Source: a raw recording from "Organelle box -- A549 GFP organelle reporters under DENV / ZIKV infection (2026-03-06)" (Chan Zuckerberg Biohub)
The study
Live A549 human lung adenocarcinoma cells, each well carrying one of six GFP organelle markers, were imaged in 3D every 6 h on a spinning-disk confocal, in two uninfected wells, a Dengue-infected and a Zika-infected well.

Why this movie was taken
It is one uninfected control field (well B4) in a collection made to compare organelle markers with and without infection; it was not chosen for what it shows and may be uneventful. For this marker there are 17 control, 9 Dengue and 8 Zika fields; fields of one well may overlap and are not independent replicates. Left: GFP-tagged ATG101, a marker for autophagosome formation sites, as a maximum projection that may not span the cells' whole depth, reduced in size, gamma 0.7, fixed contrast, brightest parts possibly saturated. Right: label-free phase, reconstructed from brightfield, one plane. Scale 0.353 µm per pixel. Only 4 frames, at 0, 6, 12 and 18 h after the first frame; cells can move, divide or detach unseen between frames. No correction for bleaching, drift or focus was added. The predicted nucleus and membrane channels are not shown.

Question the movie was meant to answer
Without virus, how are the ATG101 signal, cell shape and cell number arranged, and do they change over 18 h?

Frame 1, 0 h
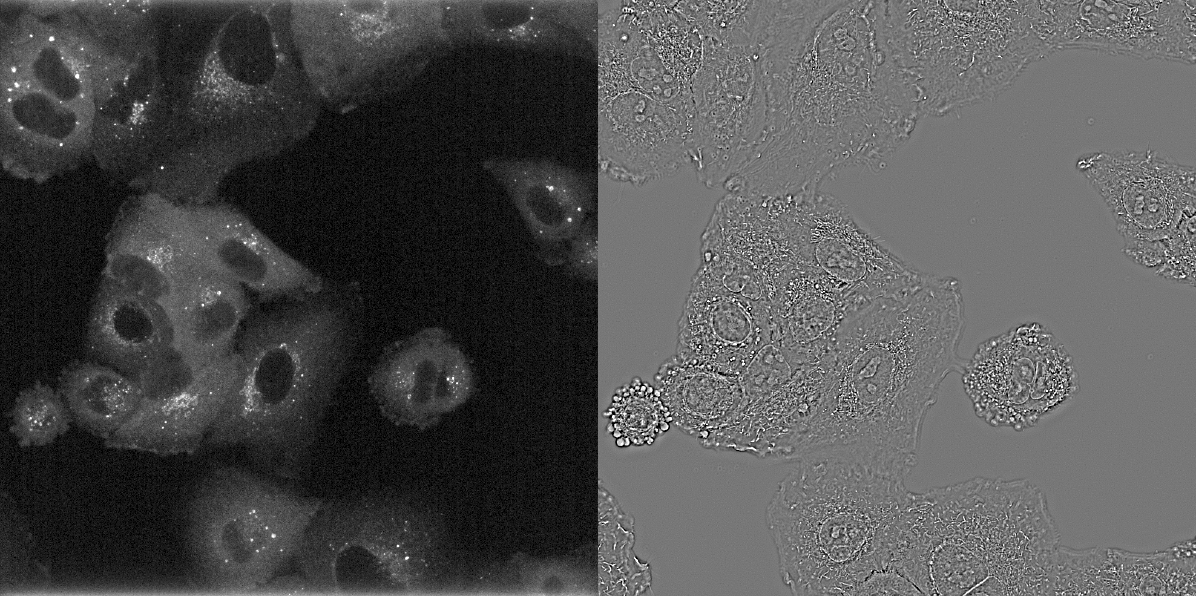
These A549 cells, a lung carcinoma line with epithelial character, carry GFP on ATG101, which binds and stabilises ATG13 in the ULK1 kinase complex with FIP200. In other work, nutrient-fed cells keep mTORC1 active and most of this complex idle in the cytosol; when mTORC1 activity falls, the complex gathers on ER-associated sites and starts autophagosomes, each lasting only minutes. Pictures 6 h apart therefore sample the standing pattern rather than follow single events. This uninfected field supplies the baseline against which Dengue or Zika effects could be judged.

At the start, the cells hold much of their ATG101 in a diffuse cytosolic pool that is weaker in the nuclei, with expression differing between neighbours. Many also concentrate it in a fine, granular or net-like patch on one side of the nucleus, plus a few brighter dots. The dots could be initiation sites, but without a second marker they could also be aggregates or autofluorescent lysosomes; the patch probably lies near the Golgi and endosomes.

The culture is subconfluent: spread cells form islands with open substrate to move or divide into. Two cells are compact, and the smaller, beside the central island, is covered in blebs, so it may be dying, dividing or poorly attached.

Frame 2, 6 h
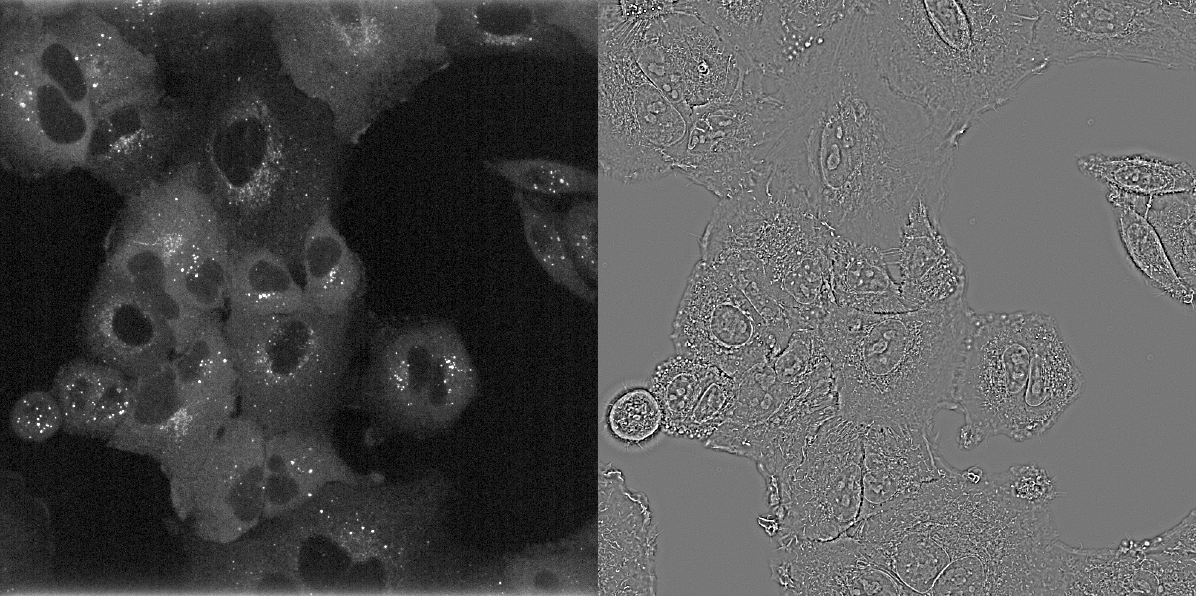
The culture is growing and closing its gaps: cells cover roughly 70% of the field, up from about 60%. Where the central island had one cell at its upper right edge, two smaller cells with paired nuclei now sit side by side, and a sharp new border separates two cells below the island, so both sites probably divided unseen. The cell touching the blebbing one now shows two nuclei instead of one, and the detached group across the large gap has gained sharp new borders, so these may have divided too. The large cell above has moved its nucleus about 34 µm toward the island, helping to bridge the open space. The compact two-nucleus cell has flattened, probably re-spreading after a division, with or without completed cytokinesis. The smaller blebbing cell is now smooth and round, with thin fibres radiating from its edge and no clear nuclear shadow. This looks like mitotic rounding, though loose attachment is possible, and argues against its having broken up by apoptosis.

ATG101 is more punctate in several cells, notably the probable daughters, the flattened cell and the large island cell, where the juxtanuclear patch now reads as separate dots. Neighbours keep the net-like patch and the diffuse pool persists, so the change is uneven. More initiation sites, aggregates, autofluorescent lysosomes or a focus difference could explain it. The round cell also keeps many dots. In other work, mitosis suppresses new autophagy sites, which otherwise last about 3 minutes (PMC7138195), so if this cell is mitotic its dots are probably something else.

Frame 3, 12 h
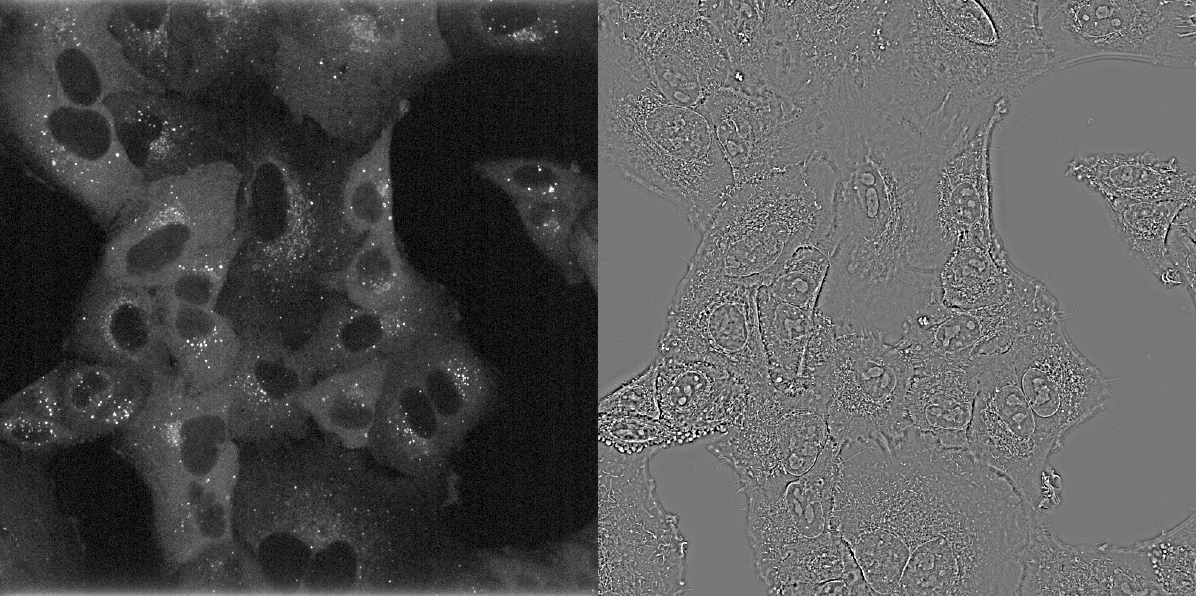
The cells keep spreading, and most of the central gaps are now bridged, with cells covering a little over three quarters of the field. The large upper cell has shifted its nucleus about 22 µm further toward the island and extended a thin sheet into it. The pair thought to be daughters at 6 h has probably become the two cells stretched along the large gap's smooth edge. Where the large island cell sat there are now two cells with similar dim cytosol, probably its progeny, though the division went unseen. The two-nucleus cell has joined the island with its nuclei still adjacent and its dots clustered on their outer sides, as in two daughters side by side or one binucleate cell.

Where the smooth round cell sat, two spread cells now lie against each other along a sharp border, each with its own nucleus and a still-beaded rim. The round cell had therefore probably been in mitosis and has divided, though one of the two could have entered across the nearby field edge. Either way, the earlier suspicion that it was dying no longer fits.

ATG101 keeps its diffuse pool and juxtanuclear patches, and both new cells are rich in dots. If the gap-edge cells are that earlier pair, their bright clusters have given way to finer granules, while other cells remain strongly dotted. This argues against culture-wide autophagy induction, but does not measure flux.

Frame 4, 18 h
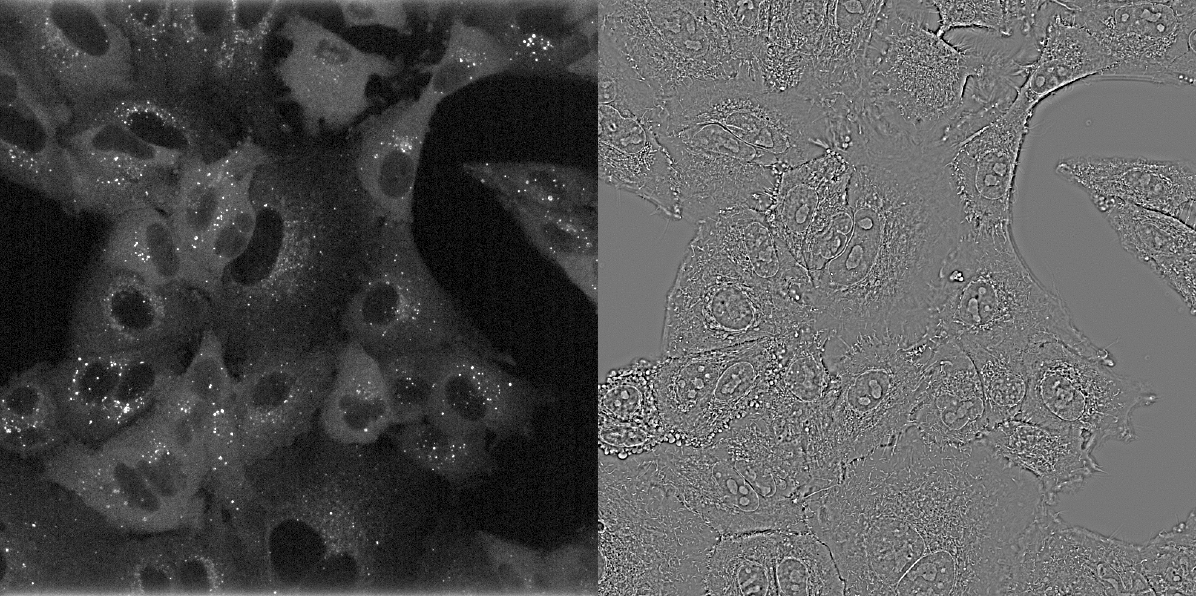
The epithelial sheet keeps closing space, now covering over four fifths of the field, but is being remodelled as it does so. Spreading cells, including one with strong diffuse ATG101 and paired nuclei, have closed the lower-left gap. Above the island, though, a broad flat cell of 12 h seems to have been replaced by two smaller cells with similar bright cytosol, small nuclei and a sharp border. Around them lie openings almost as free of ATG101 as bare substrate and crossed by fine fibres. The flat cell probably rounded up and divided, pulling away from its neighbours; retraction without division is the alternative. Neither small cell shows the broad juxtanuclear patch that the flat cell carried. The large central cell has moved its nucleus about 17 µm further, and it now curves around brighter neighbours, consistent with crowding. Two bright cells still line the big gap's smooth, concave edge; if they are the 12 h pair, they have moved some 30 to 50 µm along it. The edge's shape suggests tension borne by stretched cells.

At the right tip of the island, the paired nuclei now probably lie farther apart in separate cells, which favours two daughters over one binucleate cell.

ATG101 still combines a cytosolic pool, juxtanuclear granules and cell-specific dots. The paired nuclei at the left island edge are ringed by bright dots, while the perinuclear ring nearby barely changes. Dots are denser per covered area than at 0 h, but nuclei are too, so this is mostly crowding rather than a clear change per cell. Brightness alone cannot separate initiation sites from aggregates or lysosomes.

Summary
ATG101 stabilises ATG13 in the ULK1 complex. In other work, nutrient-fed cells keep much of this complex diffuse and recruit it briefly to ER-associated sites that start autophagosomes. Here, uninfected A549 cells kept a cytosolic ATG101 pool with juxtanuclear granules and variable dots throughout, while the sheet around that pattern grew. At 0 h the cells formed islands separated by open substrate. By 6 h, new small neighbours and new cell borders suggested several unseen divisions, and a large cell was moving toward the central island. Some cells became more punctate, but others did not. By 12 h that cell and stretched gap-edge cells had bridged much of the central space, and two cells had replaced the blebbing, then round, cell. By 18 h cells had closed the lower-left gap and crowded the centre, while openings surrounded two small cells above that probably came from one flat cell. The culture was thus growing and rearranging without a clear common shift in ATG101 per cell.

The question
The movie answers this partly. All four frames show diffuse ATG101, mostly weaker in nuclei, plus juxtanuclear granules and dots that differ strongly between neighbours. Cells covered about 60, 70, 78 and 85% of the field at 0, 6, 12 and 18 h, and visible nuclei rose from a little over 20 to roughly 35 or more, probably through division and entry across the field edge; their shares are unknown. Distinct dots became about 40% denser per covered area, but because nuclei also became denser, dots per nucleus changed little. Two other control fields, one from each well, gained cover too, with a smaller net rise in dot density that came only by 18 h. One marker cannot identify the dots or measure autophagic flux, and three fields cannot establish variation between wells.

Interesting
1. One cell at the left of the central island appears to keep a granular ATG101 ring around its compact nucleus from 0 to 18 h, while the nucleus moves less than 10 µm. Initiation sites last about 3 minutes in other work (PMC7138195), so this could be repeated initiation near the nucleus, or stable aggregates or lysosomes. Its persistence is fairly sure, its identity unknown. Imaging every minute with FIP200, WIPI2 and LAMP1 markers would distinguish these.

2. The cells bordering the large gap form a smooth, concave edge at 12 and 18 h, unlike the ragged right tip of the island; part of the gap's border was already smooth at 0 h. In other epithelia, concave edges advance in a purse-string-like way (PMC12527913), so these cells may share a contractile actomyosin cable. The shape is clear, the mechanism a guess. Actin and myosin staining, laser cutting and myosin inhibition would test it.

3. The small cell left of the island blebs at 0 h, is smooth and round at 6 h, and gives way to two bordered cells by 12 h. This is probably a division and argues against apoptosis. The round cell is full of ATG101 dots, although mitosis suppresses new autophagy sites in other work (PMC7138195); if it was mitotic, those dots are probably aggregates or lysosomes. That it was mitotic is likely but not certain. Imaging every 5 minutes with chromatin, caspase and WIPI2 reporters would decide.

